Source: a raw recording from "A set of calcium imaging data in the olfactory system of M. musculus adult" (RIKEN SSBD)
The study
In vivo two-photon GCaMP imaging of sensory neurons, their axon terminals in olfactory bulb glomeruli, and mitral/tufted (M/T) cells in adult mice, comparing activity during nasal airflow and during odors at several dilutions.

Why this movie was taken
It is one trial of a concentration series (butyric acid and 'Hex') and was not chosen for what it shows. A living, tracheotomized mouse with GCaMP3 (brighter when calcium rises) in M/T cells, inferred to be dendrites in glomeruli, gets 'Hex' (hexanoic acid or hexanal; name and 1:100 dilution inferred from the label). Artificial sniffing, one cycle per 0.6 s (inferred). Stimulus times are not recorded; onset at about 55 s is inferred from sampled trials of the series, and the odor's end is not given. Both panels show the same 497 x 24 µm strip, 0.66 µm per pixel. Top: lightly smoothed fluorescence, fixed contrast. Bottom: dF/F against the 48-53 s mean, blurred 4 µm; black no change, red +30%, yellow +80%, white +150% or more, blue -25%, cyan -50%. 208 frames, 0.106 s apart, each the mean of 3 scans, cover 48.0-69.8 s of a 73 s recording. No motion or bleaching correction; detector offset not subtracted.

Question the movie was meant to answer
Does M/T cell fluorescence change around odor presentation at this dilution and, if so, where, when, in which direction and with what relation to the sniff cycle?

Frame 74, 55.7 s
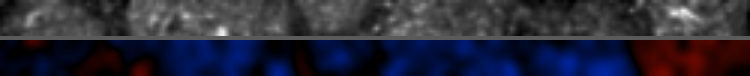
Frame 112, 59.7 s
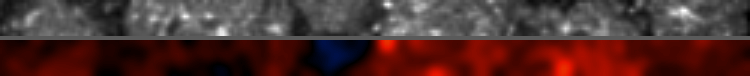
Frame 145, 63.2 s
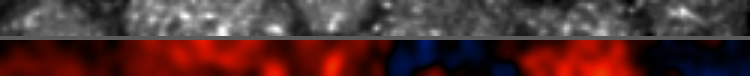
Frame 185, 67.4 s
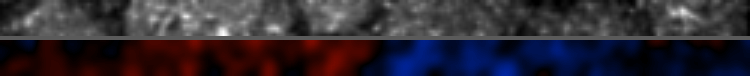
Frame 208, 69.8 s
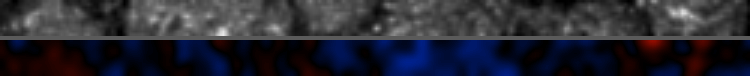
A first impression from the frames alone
Glomeruli change sign in sequence around 61-62 s, and the late-excited neighbour starts before the far-end excitation has ended. Seen: at 60.4 s the neighbour is near baseline. By 61.1 s it is sharply raised across its full width and ends at its borders, while the small glomerulus is still below its mean. The small glomerulus rises only by 61.7 s, about one sniff later. The notes put the last excited far-end pulse at 61.3 s, and that glomerulus is clearly lowered at 62.3 s. The neighbour's rise therefore overlaps the far end's final excited sniff, so it cannot simply be release from inhibition after far-end output stops. Inference: odor offset may reach each receptor's sensory neurons at a different time, a falling concentration may relieve receptor antagonism or inhibition at different thresholds, or the neighbour may be building up slowly, since the notes report a creep from 59.5 s. Offset responses are known in bulbar interneurons, but an ordered glomerulus-by-glomerulus M/T handover is worth measuring. The notes say other 'Hex' dilutions repeat it; those trials are not shown here.

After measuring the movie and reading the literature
Smell centres swap on and off around odor end
At about the time a smell is presumed to end, some output units in one mouse's olfactory bulb drop below resting level while others brighten within about a second; this resembles odor "off" responses already described in mice, and the exact order among the units is not firm.

Each glomerulus gathers one type of sensory neuron, and its mitral and tufted dendrites report that channel's output. The claim is that around 61-62 s glomeruli swap sign in order, with the neighbour (B) rising before the far-end glomerulus (F) stops.

The tests that would decide the cause cannot be run. There is no valve record, altered odor duration, blank trial or axonal signal. Odor end is inferred.

In this movie the swap is real. B jumps by 31% of baseline at 61.3 s, against a largest pre-odor jump of 13% in 50. F gives a full last pulse in that sniff, then falls by 42%. The small glomerulus C turns from below to above baseline. Shift, saturation and repeated frames do not explain it. B's step precedes F's fall however sniffs are binned (12 of 12).

The order is softer. B creeps upward for seconds beforehand, and A and E step with it. Measured without sniff bins, C follows B by about 0.3 s in two Hex trials and leads it slightly in the third, where B's main step came at 59.7 s, during odor. That is 2 of 3 for the order. Whether C or F moves first is undecided.

A swap near 61-62 s appears in 5 of 5 trials, with different members for the two odors: butyric acid drives C, which then stops, while D, suppressed, rises. So membership follows odor, not location.

An odor-offset event fits best. Suppression followed by overshoot was counted for C in Hex (3 of 3) and D in butyric acid (2 of 2), though C's late suppression was within noise in two trials. It is not a general rule: A and E step in Hex without being suppressed beforehand, and E in butyric acid overshoots in 1 of 2. B in Hex was already above baseline before the switch in 3 of 3, so it probably combines slow build-up with an offset step. The reader was right that F's silence cannot start B. Receptor effects in the nose, inhibition in the bulb, uneven washout, and contamination or flow changes all remain open; F hardly depends on dilution, which favours caution.

Anticorrelated ON and OFF glomeruli in mouse mitral/tufted dendrites, with rebound after suppression, are in print (PMC13066794). Slow hexanoic-acid facilitation is too (PMC8059884). What remains is an order between glomeruli within about a second, from one mouse, one strip and one trial per dilution, that does not survive every trial. The probable source paper (Iwata et al. 2017) could not be read.

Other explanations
These are not mutually exclusive.

1. Slow facilitation of excitation in B during odor (about 50% as a contributor).
- For: creep in 3 of 3 Hex trials; main step before offset at 1:8100. PMC8059884 gives hexanoic acid as an example of slow facilitating glutamate.
- Against: an extra B step at about 61.3 s in 2 of 3, shared with A and E; initial dip in 3 of 3.

2. Falling concentration relieves receptor antagonism, receptor inhibition or sensory-neuron block at different thresholds (about 35% as site).
- For: A and E also step at the presumed fall, without needing prior suppression; B steps earliest in the most dilute trial.
- Against: B step time is not graded (61.28, 61.37, 59.73 s for 1:100, 1:900, 1:8100). No axonal data.

3. Release from lateral inhibition by D or several glomeruli (about 35% as site).
- For: B rises as D and F decline over 57.2-60.9 s; r(B,D) = -0.65, -0.85, -0.95; r(B,F) = -0.80, -0.79, -0.84.
- Against: about 7 sniffs of shared trend each; does not explain A or E. D is still at +15 to +34% while B rises.

4. Contamination or flow change at valve switching (about 20% as main cause).
- For: F responds about equally across an 81-fold dilution (+26 to +42%). By file number the Hex trials followed butyric acid trials, and C is strongly driven by butyric acid, so residue could be unmasked. No blank.
- Against: members and signs differ between odors.

5. Motion, focus, bleaching or scaling (under 3%). Checks: opposite steps in adjacent regions with almost no shift in the main movie.

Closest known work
PMC13066794 (passages opened), nearest. Same: M/T dendritic GCaMP in mouse glomeruli, 5 s odors; distinct, anticorrelated ON and OFF glomerular ensembles; discusses rebound after suppression and suppression after offset, and proposes release from odor-evoked inhibition. Differs: awake mice, four other odors; in the passages read I saw no sniff-by-sniff order between glomeruli and no dilution series. What is left as new is only that order, which is not firm here.

PMC8059884 (opened). Same: slowly facilitating glutamate input, hexanoic acid as example; M/T suppression nearly always mirrored in glutamate. Differs: no offset order in the passages read.

PMC6397952 (opened). Same: some M/T cells signal one-sniff concentration changes. Differs: almost all such responses (46/49) fall with decrements.

PMC3578271 (opened). Same: OFF responses whose latency follows odor duration. Differs: juxtaglomerular interneurons.

PMC7335155 (opened): receptor antagonism with mixtures; no offset match. It cites Inagaki et al. 2020, not opened.

PMC11908152 (opened): no offset text matched. PMC13116878 (opened): basal glomerular activity.

Patterson et al. 2013 (odor afterimage) was seen only as a reference.

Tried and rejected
- Bin-phase and midpoint tests of the order: a one-sniff B-C lag is not robust (about 0.3 s in two Hex trials, reversed at 1:8100). B's largest step precedes F's fall in 12, 8 and 8 of 12 bin choices at 1:100, 1:900 and 1:8100. My first draft's "C rises in F's drop sniff, 3 of 3" holds for one binning and 25 of 36.
- "Suppressed glomeruli rebound" as a rule for all: rejected (A and E in Hex; E in butyric acid 1:8100; B already raised in Hex).
- Drift or focus: main-movie shift 0.1 native pixel; up to 0.7 enlarged pixel (0.2 native) in butyric acid; rejected.
- Gap regions as blank controls: not clean.
- Dilution-graded B onset: not graded.
- One order of glomeruli for both odors: rejected.
- Release from F alone: rejected for B, undecided for C.

